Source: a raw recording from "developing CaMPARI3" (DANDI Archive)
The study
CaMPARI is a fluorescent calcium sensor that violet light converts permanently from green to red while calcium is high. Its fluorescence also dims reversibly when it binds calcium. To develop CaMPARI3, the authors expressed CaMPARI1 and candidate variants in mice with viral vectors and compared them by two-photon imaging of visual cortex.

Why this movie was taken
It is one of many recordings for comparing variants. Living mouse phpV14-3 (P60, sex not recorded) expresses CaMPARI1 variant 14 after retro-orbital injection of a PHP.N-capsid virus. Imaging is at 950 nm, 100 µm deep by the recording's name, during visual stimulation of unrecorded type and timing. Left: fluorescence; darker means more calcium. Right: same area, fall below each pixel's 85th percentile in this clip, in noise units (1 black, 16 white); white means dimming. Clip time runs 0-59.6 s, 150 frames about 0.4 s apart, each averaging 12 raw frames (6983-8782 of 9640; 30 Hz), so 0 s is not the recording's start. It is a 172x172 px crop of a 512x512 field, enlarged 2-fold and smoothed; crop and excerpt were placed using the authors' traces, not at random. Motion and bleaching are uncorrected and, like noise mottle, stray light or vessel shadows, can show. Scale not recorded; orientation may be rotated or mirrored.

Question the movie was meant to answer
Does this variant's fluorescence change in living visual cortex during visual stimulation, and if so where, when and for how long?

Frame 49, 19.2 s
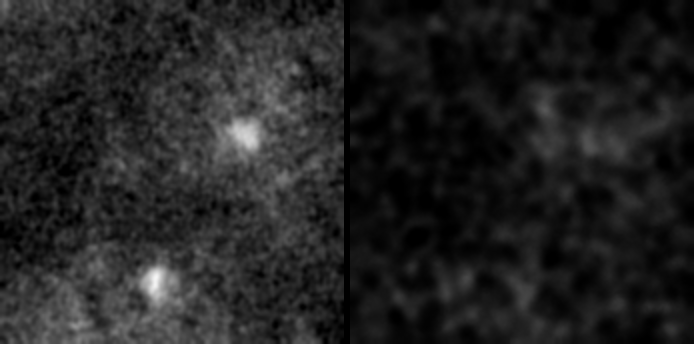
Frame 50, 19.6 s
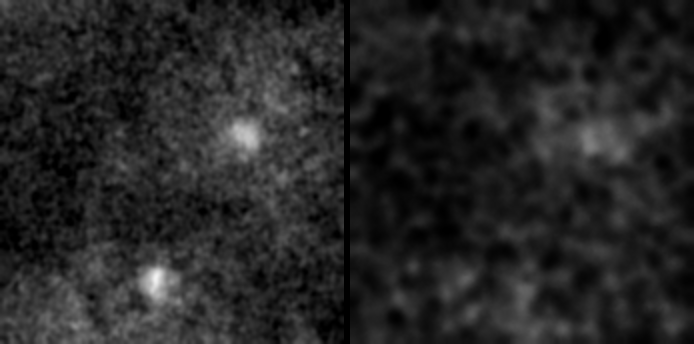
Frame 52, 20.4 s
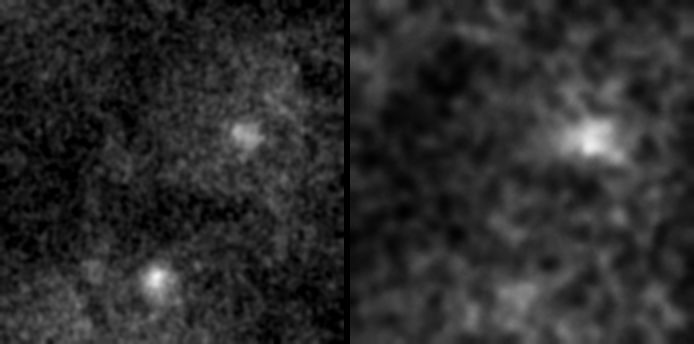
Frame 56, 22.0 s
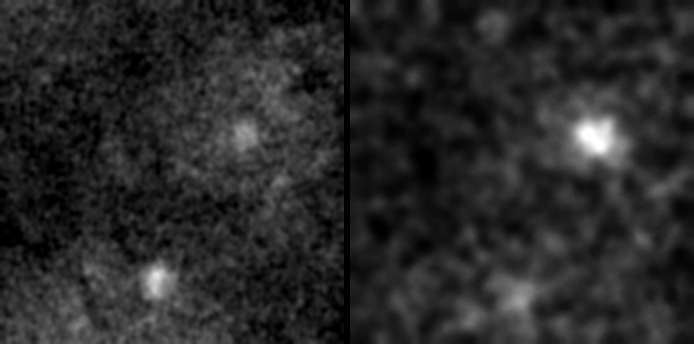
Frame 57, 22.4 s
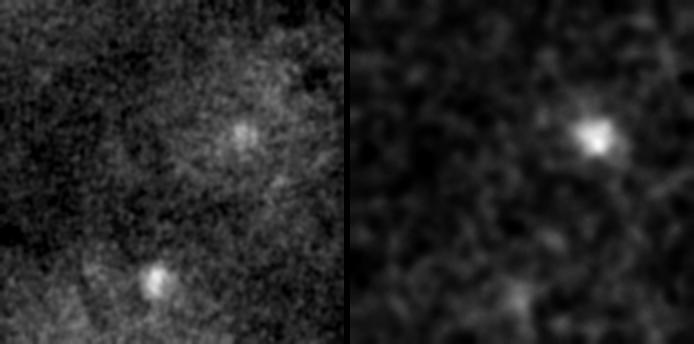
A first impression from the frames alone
One large, slow, reversible dimming confined increasingly to a single probable cell. Seen: the upper structure begins dimming with the tissue near 19.2 s, far exceeds it by 20.4 s, bottoms out at 21-22 s, is the only clearly dimmed place at 23.6 s and regains full brightness by about 28 s. Known: calcium binding dims CaMPARI reversibly. Inference: a local calcium rise in one cell is the leading reading, because the dimming outlasts the broad change by 3-4 s and leaves no lasting loss. It happens once in a minute, so it is either a rare response or spontaneous activity.

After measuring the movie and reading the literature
One brain cell's sensor dims, then recovers
In a mouse's visual cortex, one of two bright cell-like spots dimmed by about a quarter and recovered over roughly ten seconds, probably because its calcium rose during a burst of activity in the surrounding tissue; whether a visual pattern caused it could not be tested.

What cannot be tested comes first: there is no reference fluorophore, depth stack or stimulus log, and the clip holds one event. Its cause and the cell's type are therefore inferred.

The dimming is real. One of two bright soma-sized structures loses about 25% of its raw signal, bottoms at 21.2-21.6 s and recovers. Against the surrounding tissue the excess fall is nine times the residual noise and lasts from about 19.2 to 30 s; a stricter comparison with the adjacent ring still leaves z -3.9, against upward noise of 2.4. It is not purely single-cell. Tissue 60-90 display pixels away dims by 10%, and a flank of the lower cell by 17-19%. The tissue leads by 0.15-0.26 s and recovers faster (tau 2.2 s against 3.5 s), so the dimming contracts onto the soma.

Lateral movement is excluded beyond 0.4 display pixels, and focus loss is unlikely because width and nearby processes are preserved. Gain changes predict too small a fall here and too large a fall in the lower cell. Averaging cannot make a ten-second dip, though choosing the clip for its clearest dip exaggerates how typical it looks. A calcium rise is the best reading, about 80%.

Once per minute does not by itself imply rarity. The neuropil of six movies from five mice shares an 8-second rhythm locked to recording start (scan-corrected p 0.0025 with this event masked, and without this movie). A published protocol of eight directions, 4 s grating and 4 or 8 s grey, five repeats, would last 320 s with 4 s grey; these recordings last 321 s. If it was used, each direction appears only once in this clip. The event begins near an inferred onset, but about 0.6 s before this movie's own mean, with roughly 15% chance of coincidence. The opposite direction evoked little, and other movies' dips are scattered in phase. Visual drive stays at about 45%, a spontaneous burst about 40%.

Soma-centred dips appear in five of five other movies, but clearly exceed upward noise in only three; the same mouse's other recording is not among them. Across all six, 5 of 22 bright structures pass.

The nearest paper opened, PMC9871923, already reports CaMPARI1 neurons in mouse visual cortex dimming to gratings at 950 nm. What remains new is one example in variant 14; no CaMPARI3 paper was found. The full 321 s trace, aligned to the stimulus, would decide between visual and spontaneous causes.

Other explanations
1. Spontaneous or state-linked network burst recruiting this cell, about 40%, within the calcium reading. For: field-wide dip, tissue slightly leads, early onset, no opposite-direction response. Against: onset near the inferred grating time. Missing test: stimulus log.

2. Astrocyte, not neuron, about 10%. For: slow recovery to 30 s, radial processes, no visible dark nucleus. Against: the cell starts within 0.15-0.26 s of the neuropil. A related study used PHP.N-SYN1; the promoter here is not recorded.

3. Axial focus shift, about 7%. For: no reference fluorophore or depth stack. Against: shift within 0.4 display px, unchanged width, fine processes still visible, lower bright cell dims only as much as its own surround.

4. Blood-volume change or shadow, under 5% for the soma; it may contribute to the broad 7-12% part and cannot be separated there.

5. Laser or detector gain, under 2% for the soma: predicted 57 units, observed 95; lower cell predicted 54, observed 36.

6. Bleaching or photoconversion: excluded as the whole cause by recovery.

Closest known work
Nearest: PMC9871923 (opened, passages). Same: CaMPARI1/2 dynamic recording in mouse V1 at 950 nm, 30 Hz, 512x512, about 300x300 um, drifting gratings; some neurons dim during stimuli; Figure 4A caption describes example traces, Figure 4D median peak responses -0.105 (CaMPARI1) and -0.072 (CaMPARI2). Differs: local AAV injection, no variant 14. Left as new: only one example in variant 14, with a broad dip not described in the passages read.

PMC6202339 (opened, passages). Same: CaMPARI2 in mouse V1 with gratings, and slow calcium unbinding of CaMPARI1. Differs: no variant 14.

PMC10570384 (opened, passages). AAV-PHP.N-SYN1-flex-CaMPARI2 in cortex for snapshots; dynamic recording mentioned. Differs: photoconversion read-out.

PMC387267 and PMC4632942 (abstracts only): spontaneous astrocyte calcium in cortex; bears on the astrocyte rival only.

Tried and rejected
Rejected: lateral motion and large defocus; duplicated frames; pure proportional dimming.

Stray screen light as source of the 8 s rhythm: not supported, since amplitude is larger in the brightest than in the darkest blocks in 6 of 6 movies, but correlation is weak in two (r 0.25, 0.29).

Locking of the selected dips to the 8 s cycle: not general. In rec_15979816 the core itself follows 8 s (R2 0.45), a positive control.

Onset precision: a small frame-rate error moves phase by about 0.3 s (8.00 v 7.99 s), so locking of this event is unproven.

Averaging and excerpting: 12-frame averaging and 0.40 s smoothing blur onset by a few tenths of a second but cannot create a 10 s dip. The 85th-percentile baseline shapes the right panel only; I measured the left panel. Choosing crop and excerpt for the clearest dip explains why a large event is in view and biases its size upward. Projection is not involved (single plane).

Literature on responses outlasting gratings gave nothing closer.

